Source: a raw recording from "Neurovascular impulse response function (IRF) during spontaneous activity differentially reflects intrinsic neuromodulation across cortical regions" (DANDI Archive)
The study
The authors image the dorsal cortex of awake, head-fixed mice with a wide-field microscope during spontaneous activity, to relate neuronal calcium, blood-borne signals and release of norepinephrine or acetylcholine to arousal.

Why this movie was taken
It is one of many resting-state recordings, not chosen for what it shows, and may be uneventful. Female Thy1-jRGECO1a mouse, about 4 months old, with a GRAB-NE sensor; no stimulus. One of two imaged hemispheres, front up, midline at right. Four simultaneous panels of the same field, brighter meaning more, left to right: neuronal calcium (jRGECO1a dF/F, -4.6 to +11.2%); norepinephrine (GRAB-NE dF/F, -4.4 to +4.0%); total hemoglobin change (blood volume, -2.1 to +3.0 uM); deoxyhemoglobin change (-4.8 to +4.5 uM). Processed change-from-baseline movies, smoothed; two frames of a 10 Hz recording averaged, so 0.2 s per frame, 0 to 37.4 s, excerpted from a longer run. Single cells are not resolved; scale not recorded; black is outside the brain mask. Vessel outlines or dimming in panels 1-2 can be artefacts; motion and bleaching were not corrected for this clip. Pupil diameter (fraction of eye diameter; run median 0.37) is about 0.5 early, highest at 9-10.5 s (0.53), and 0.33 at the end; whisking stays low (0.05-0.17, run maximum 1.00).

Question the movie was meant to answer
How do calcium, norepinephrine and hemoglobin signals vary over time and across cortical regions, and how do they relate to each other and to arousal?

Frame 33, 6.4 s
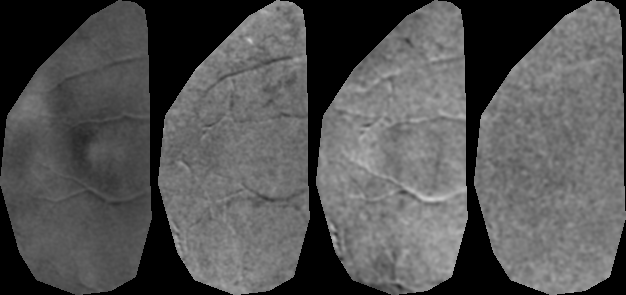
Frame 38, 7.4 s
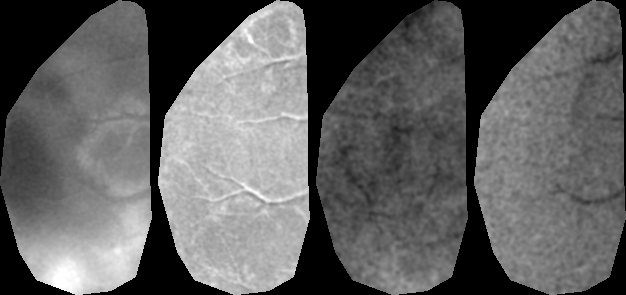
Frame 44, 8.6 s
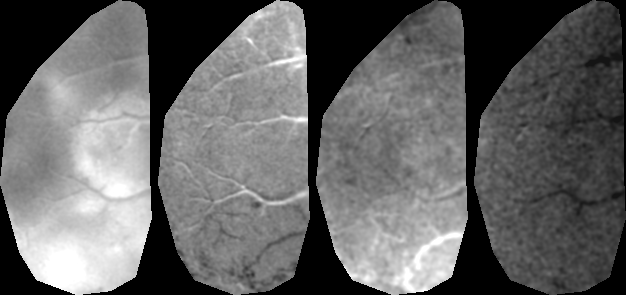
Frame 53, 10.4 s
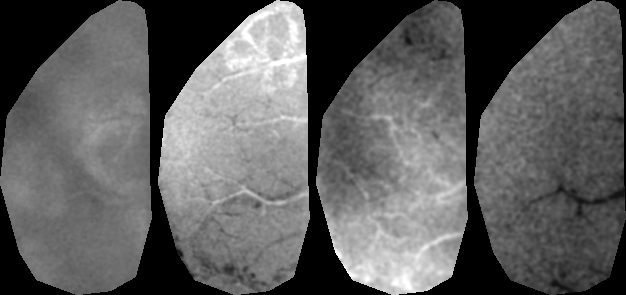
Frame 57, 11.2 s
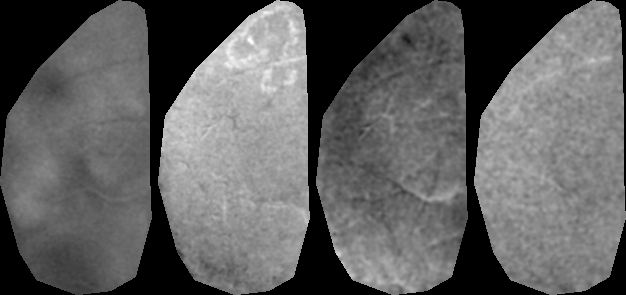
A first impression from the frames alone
The rim of the medial territory swings further than its core in both directions, with a bias that follows arousal. Seen: the sharp-edged medial area is not one unit. At 7.4-9.6 s a crescent along its lateral and posterior edge is more active than the core, forming a ring at 8.4 s. At 0.0, 6.4 and 11.6 s, and most strongly at 22.4, 30.4 and 33.0 s, the same crescent is the quietest tissue while the core is spared. Knowledge: representations in somatosensory cortex are bordered by zones with different thalamic and callosal input. Inference: the rim may be a separate subfield with strongly state-dependent excitability, bursting when the pupil is wide and falling silent when it is narrow. Uneven indicator expression would enlarge rim swings but should not make rim and core move independently.

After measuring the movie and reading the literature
Medial rim outswings core; cause and arousal link open
In one hemisphere of one mouse, the edge of a medial patch of cortex brightened more than its centre in all 11 large calcium events, but these clips cannot tell a separate subfield from a local difference in signal gain, or arousal from event size.

First, what could not be tested: baseline fluorescence, area borders and touch maps are unavailable, so the cause of any rim-core difference is inference.

Seen. In the main clip the rim of the medial patch passes its core in 10 of 13 peaks and 6 of 8 troughs. In a second recording of the same hemisphere it does so in 5 of 9 and 7 of 13. What repeats is narrower: in large events (core above 3.5% dF/F) the rim is above the core in 11 of 11 peaks, 6 and 5. This cut was made after seeing the data. The ring at 8.4-9.6 s is plain. The dark phase is not its mirror image: at 33.0 s a wedge runs outside the rim anterolaterally while the posterior arm stays near the core.

Arousal. Main shows no bias (rim minus core 0.14 wide, 0.12 narrow; r=0.11, p=0.36). The second recording leans towards one (slope difference 0.02 to 0.37). All large peaks occur at pupil 0.41-0.51, so event size and arousal are confounded.

Cause. The map of slope on core has a sharp crescent that correlates 0.90 between recordings, as a stable gain difference would give. Against a single fixed gain, the second recording's narrow-pupil map matches its wide-pupil map at only 0.45 although it is reliable (0.79); matched for small amplitude they agree at 0.87. The pattern there depends on event size.

I had argued that each arm follows its own outside neighbour. That holds in all six movies, but also at 100-137 arbitrary centres in each, and more strongly (0.84-0.89 against 0.66-0.82). It is no evidence for mixing at this rim; the arms are even less opposed to each other than in the null, a slight point for a bounded rim. Still, the anterolateral and posterior residuals are unrelated (-0.08), so a single rim unit is not shown.

Raw-data handling. Two-frame averaging and 1 px smoothing cannot make a crescent 10-20 px wide, but smoothing and scattered light do create neighbour correlation. The display ceiling understates the rim at 9 s. Dividing by baseline could create a gain difference. The 37-s excerpt, with one slow pupil decline, could create an apparent arousal bias.

Scope: one hemisphere of one mouse. The other four fields show no crescent, though two reach slopes slightly above 1 at shifted centres. The nearest opened paper, PMC10174627, already reports overlapping sub-areal domains; only this local crescent is left. The record does not mention it, and the source paper was not found.

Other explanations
1) Separate subfield with state-dependent excitability, about 0.12. For: visible ring; rim not a fixed multiple of core; arms less opposed than in the null. Against: anterolateral and posterior residuals unrelated (-0.08, -0.01); dark phase has another shape; no pupil effect in main; no crescent in four other fields. Touch mapping was not possible.

2) Arousal-dependent rim gain, about 0.15, not separable from event size: all 11 large peaks fall at pupil 0.41-0.51. For: rec_16124020 wide-minus-narrow slope 0.02 to 0.37 (95%), difference-pupil r=0.40, circular p=0.08. Against: main CI -0.20 to 0.18; in main 3 of 4 peaks at pupil 0.38 or less still have rim above core; same map at small amplitude.

3) Haemoglobin or motion, about 0.05. HbT rim-core difference correlates 0.39 with the calcium difference in main, 0.15 or less in rec_16124020, peaking about 0.8 s later; rim/core HbT gain is 1.05. For: the correction itself could not be checked. Against: timing, and vessel lines do not form the crescent.

4) Ordinary limb/trunk sub-maps, each arm a different body part, about 0.18: arms differ; untested without touch maps.

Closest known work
Nearest opened: PMC10174627 (passages): data-driven widefield segmentation into about 115 overlapping domains per hemisphere, repeatable within an animal. Same: sub-areal signal domains. What is left: a crescent of larger amplitude at one territory's edge, in one hemisphere.

PMC6181368 (passages): Thy1-jRGECO1a expression differs by line, region and layer. Same indicator, possible gain source; no crescent in passages read.

PMC10097678 (passages): transitional zone between forelimb S1 and motor cortex, dysgranular zone lateral to it. Relevant to rival 1; tests proprioception.

PMC5883328 (passages): arousal effects differ between cortical areas; not within a territory.

PMC5938399, PMC6021490 (not opened, abstract openings): axons in the dysgranular zone around the barrel field; border-crossing axons.

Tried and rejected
Fixed single gain: fails in rec_16124020 at small amplitude. Neighbour mixing as special to the rim: fails the null. Label of artefact: dropped, since its cause was not tested. Saturation: rim above 85% of ceiling excluded, main excess remains (slope 1.16). Pupil: circular shift and block bootstrap. Rim-core lag: none at 0.2 s. Not runnable: expression, atlas, touch.

